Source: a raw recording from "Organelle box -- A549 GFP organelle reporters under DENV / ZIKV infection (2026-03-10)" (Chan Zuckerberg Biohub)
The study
Live A549 human lung adenocarcinoma cells, each well carrying one GFP-tagged organelle marker (NPM1, H2BC21, ACTB, SLC3A2 or G3BP1), were imaged in 3D every 6 h on a spinning-disk confocal in two uninfected control wells, a Dengue-virus well and a Zika-virus well.

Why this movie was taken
It is one of 16 Zika fields (well D1) with the NPM1 marker, part of a collection for following organelles under infection beside uninfected controls; it was not chosen for what it shows. Left panel: GFP-tagged NPM1, a marker for the nucleolus, as the archive's maximum projection, which may not span the cells' whole depth (gamma 0.7, fixed contrast; the brightest parts can saturate). Right panel: label-free phase of the same field, one plane. No channel reports which cells are infected. There are only 4 frames, at 0, 6, 12 and 18 h after the first; filming began a few hours after virus was added, exact delay and dose not given. Scale 0.353 µm per pixel. Cells can move, divide or detach unseen between frames. Bleaching, drift and focus are uncorrected.

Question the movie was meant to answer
In a well given Zika virus, do the NPM1 signal and the cells' number, shape and phase appearance change over 18 h, and if so how and in which cells?

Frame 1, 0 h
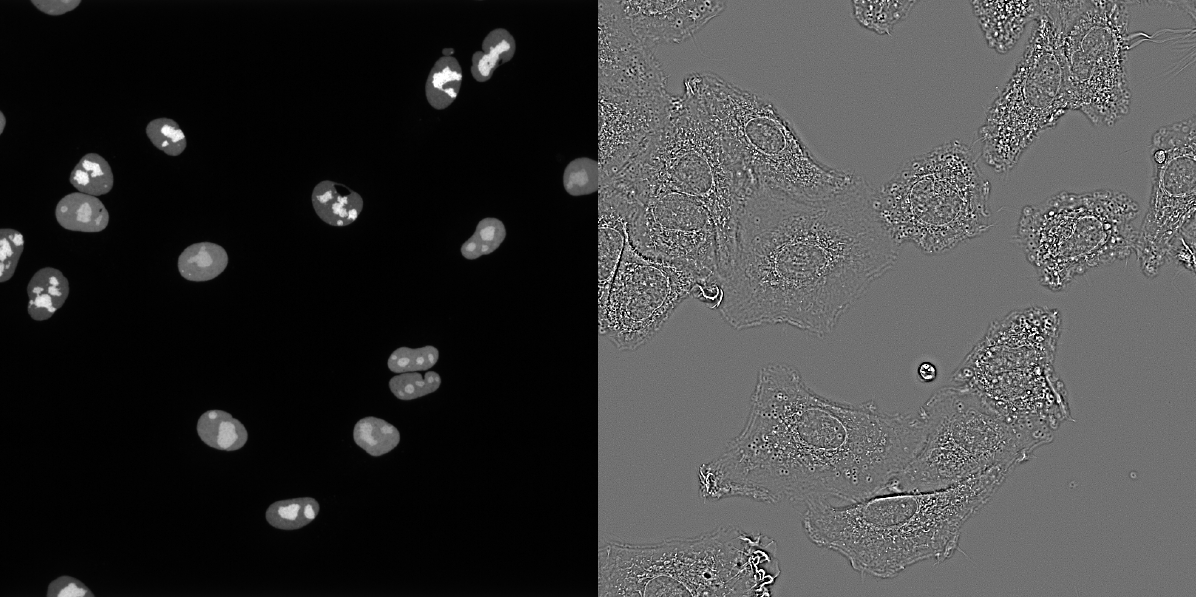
These A549 lung carcinoma cells build ribosomes in their nucleoli, where NPM1 helps assemble the granular component, the outer layer in which ribosomal subunits mature. NPM1 exchanges continually with a nucleoplasmic pool, so its distribution reflects rRNA production and nucleolar stress. Zika virus replicates on ER membranes in the cytoplasm, but in other work flavivirus capsid protein also enters nucleoli. The experiment asks whether infection redistributes NPM1 or changes cell number and form.

At this start, hours after virus was added, the roughly nineteen nuclei in view all keep NPM1 in distinct nucleoli. The contrast with nucleoplasm varies: some cells hold intensely bright, lobed nucleoli in dim nucleoplasm, others dimmer nucleoli in a brighter pool. Expression level, cell-cycle stage or stress could each explain this. Two closely apposed, indented nuclei, each with several small round nucleoli, appear to share one cell body, so they are probably a binucleate cell or recent daughters. Another nucleus has a sharp NPM1-free gap at its edge, perhaps a vacuole or invagination.

Phase shows mostly flat, spread cells with open space between them. Several have coarse cytoplasmic vesicles, but these accompany both bright and dim nucleoli, so neither feature identifies infected cells.

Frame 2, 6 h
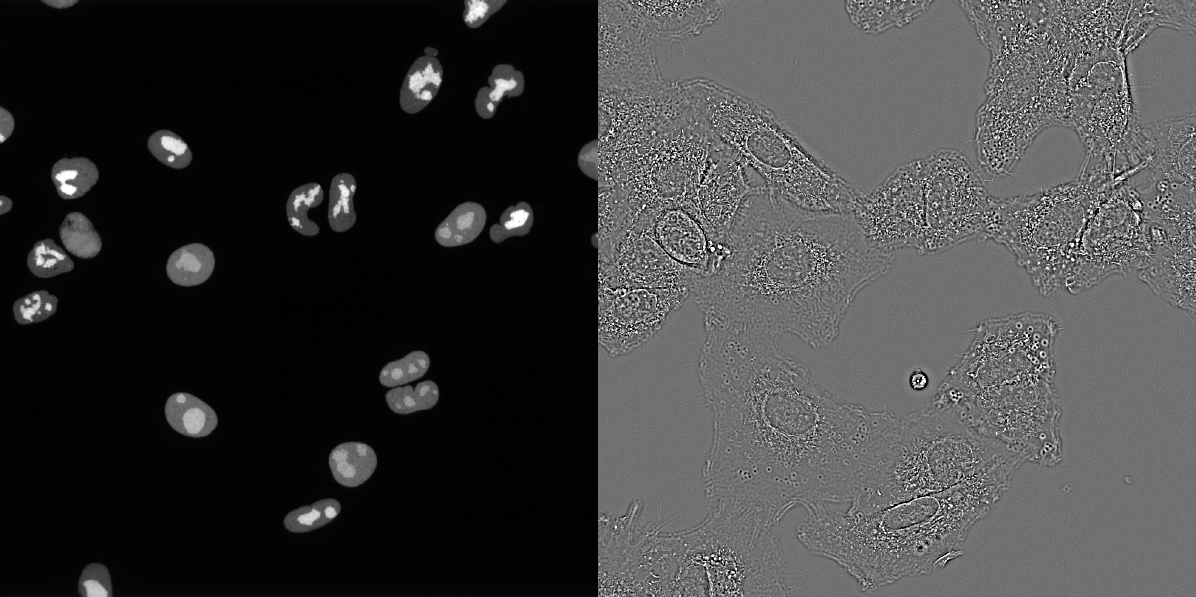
The culture is still growing and making ribosomes, with no visible cell loss. Where one nucleus had the NPM1-free gap, two nuclei now lie side by side with matching NPM1 levels, so that cell has probably divided unseen. One is deeply C-shaped; Zika replication sites can indent nuclei in other work, but a daughter reshaping after mitosis would look similar.

The clearest NPM1 change is in a left-hand nucleus, probably the one that held dim but distinct nucleoli. NPM1 is now spread through its nucleoplasm with only vague patches, while the nucleus keeps its outline. This could be prophase, when nucleoli disassemble, or nucleolar stress, infection-driven or not.

Most traceable cells keep their bright or dim nucleoli, which favours stable differences in reporter expression over a passing stage. The apposed pair has stayed together, supporting a binucleate cell. Other cells have migrated and joined neighbours, and some additional nuclei probably entered from the edges. Vesicle-rich cells remain attached and spread, so there is no clear cytopathic effect yet.

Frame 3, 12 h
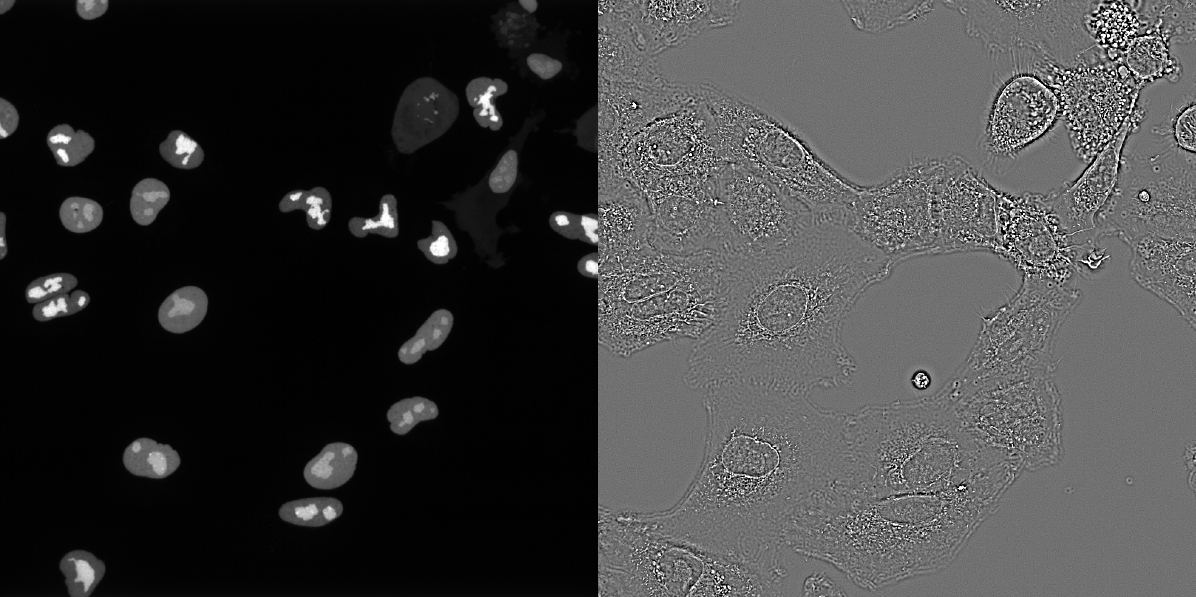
The culture keeps dividing, and mitosis can explain most of what is new. The nucleus with dispersed NPM1 has apparently been replaced by two with matching dim nucleoli, so prophase is now the better reading: nucleoli dissolved for mitosis and re-formed in the daughters.

At upper right, a cell has rounded up with retraction fibres, and faint NPM1 fills its whole body apart from a few bright fragments, perhaps nucleolar remnants. This fits early mitosis, when the nuclear envelope opens and nucleolar proteins disperse. It is probably the cell with the bright, lobed nucleoli earlier. Another rounded cell with cell-wide NPM1 lies at the field's edge.

Nearby, an elongated cell and a contracted, blebbed one each hold faint cytoplasmic NPM1 around a small nucleus with weak, fragmented nucleoli. Pairs of cells in this experiment's uninfected wells look like this, apparently just out of mitosis, so mitotic exit is likelier here than leakage; these two may be sisters. Beside them a shrunken, coarsely granular cell scatters weak NPM1 in patches and threads, and may be dying or dividing abnormally. Zika damage is possible, but no marker shows infection.

The apposed pair has separated into what look like neighbouring cells, so they were probably daughters, not a binucleate cell. Elsewhere, nucleoli persist and cells stay spread, though more nuclei are bent or lobed.

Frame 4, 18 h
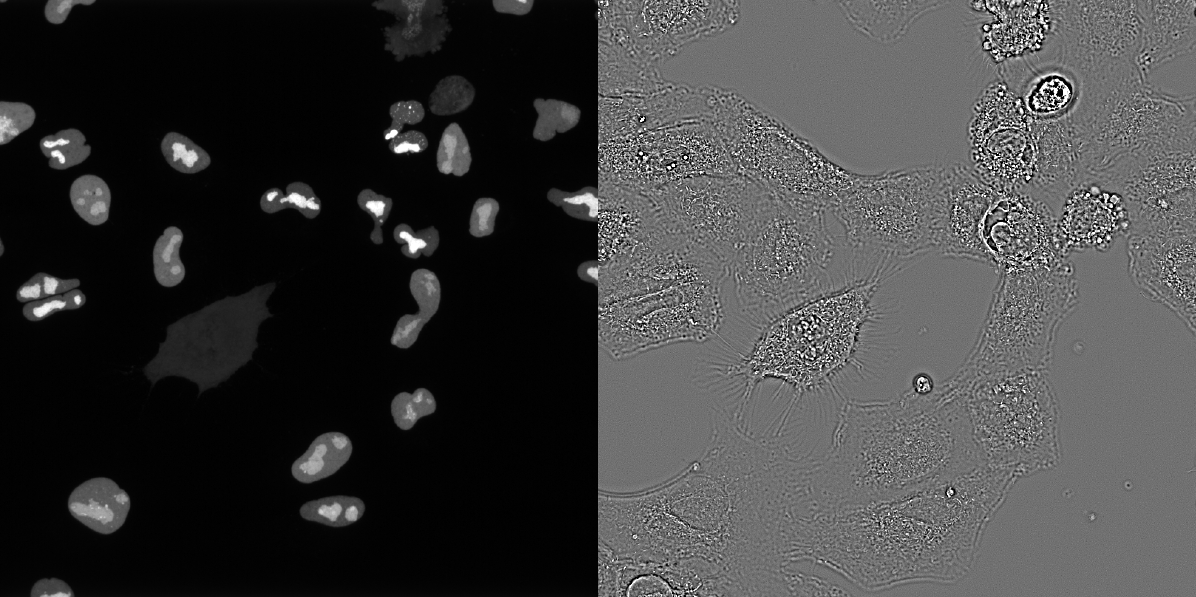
Division continues, while most cells keep spread bodies and distinct nucleoli, so ribosome production probably continues there. In the centre-left, a broad, flat cell with a clear nucleolus has pulled in to a spindle trailing retraction fibres. NPM1 now fills it faintly with no nuclear boundary, slightly depleted where phase shows a clump of worm-like bodies, probably condensed chromosomes. An equally angular cell in an uninfected well has diffuse NPM1 with a dark slit like a metaphase plate, so mitosis fits here without injury.

At upper right, a blebbed, granular cell holds faint NPM1 throughout its body and brighter NPM1 on a central mass that narrows beside a furrow. In other work NPM1 coats mitotic chromosomes (PMC4032110), and a blebbing, cleaving cell in an uninfected well looks similar. Late division, perhaps with lagging chromatin, therefore fits at least as well as death.

The cell that rounded at 12 h has left no clear matching daughters, only a small, refractile cell with dim, nucleolus-poor NPM1, perhaps that cell dying or arrested. Beside it, a granular cell keeps bright nucleoli, but its nucleus is pinched into lobes dotted with fine NPM1 specks; nucleolar stress or reassembly after mitosis could cause this. Another cell is contracted and blebbed, yet keeps a distinct nucleolus.

Some upper-right changes could be Zika cytopathic effect, but rounding and blebbing also accompany division in uninfected wells.

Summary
A549 nucleoli concentrate NPM1 where ribosomal subunits mature, while a mobile pool fills the nucleoplasm; nuclear envelope breakdown releases NPM1 through the cell. At 0 h, about nineteen nuclei in view all had distinct nucleoli, with lasting differences in NPM1 contrast. By 6 h, one nucleus had apparently become two, and another had dispersed its NPM1. By 12 h, a matching dim pair near that second site suggested mitosis and nucleolar reassembly. An upper-right cell had rounded with NPM1 throughout, and two neighbours held faint cytoplasmic NPM1, as cells apparently just out of mitosis do in uninfected wells; a third was granular with scattered NPM1. By 18 h, a central-left cell was probably in mitosis and a blebbed one perhaps in late division. One small refractile cell may be dying or arrested, and one granular cell had a lobed nucleus with fine NPM1 specks. Elsewhere, cells stayed spread and nucleoli persisted, so wholesale nucleolar collapse did not occur. Cells in view rose to roughly twenty-eight through division and probably migration.

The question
Partly. NPM1 and phase appearance change in some cells, but most dispersal of NPM1 fits mitosis: at 6 h in one nucleus, at 12 h in rounded upper-right cells, and at 18 h in the central-left cell. Uninfected wells also show cell-wide NPM1, angular mitotic cells and granular blebbing around division, so these are not Zika signs by themselves. Candidates for damage are few: the scattered-NPM1 cell at 12 h and, at 18 h, the refractile cell, the specked nucleus and a contracted cell that keeps its nucleolus. Most nuclei retain nucleoli. Cell number rises rather than falls, although edge traffic prevents a true growth rate. In other work A549 cells given Zika virus at one infectious unit per cell begin rounding around 24 h (PMC9431523), so filming may end before or at the onset of overt damage. No marker identifies infected cells, and 6 h gaps hide individual fates.

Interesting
1. Nuclei become more deformed: C-shaped at 6 h, bent or lobed at 12 h, one narrowed to a neck at 18 h. By an outline-indentation measure, indented nuclei rise from 3 of 35 to 21 of 43 over three Zika fields, against 2 of 38 to 7 of 43 over three uninfected fields. Perinuclear Zika replication membranes could indent nuclei, but migration, crowding or touching neighbours could contribute. The fields come from one Zika well, one Zika field changed little, and the difference depends on how the nuclear edge is drawn, so confidence is low to moderate. Repeat in more wells with NS3 or dsRNA and lamin stains.

2. Probable sister nuclei share similar NPM1 brightness and nucleolar contrast, after the 6 h division and in the separating pair. Heritable reporter dosage could explain this, so brightness alone would be a poor infection readout. Confidence is moderate because the divisions were unseen. Track lineages every 10 minutes and measure total NPM1.

3. An upper-right nucleus carries a small NPM1-containing body at 0 and 6 h; the cell probably derived from it rounds by 12 h without clear daughters later. A nuclear bud or micronucleus could signal chromosome missegregation and predispose to mitotic failure. The body is clear; the link is speculative. Image DNA, lamin and γH2AX, with dense time-lapse in infected and control wells.

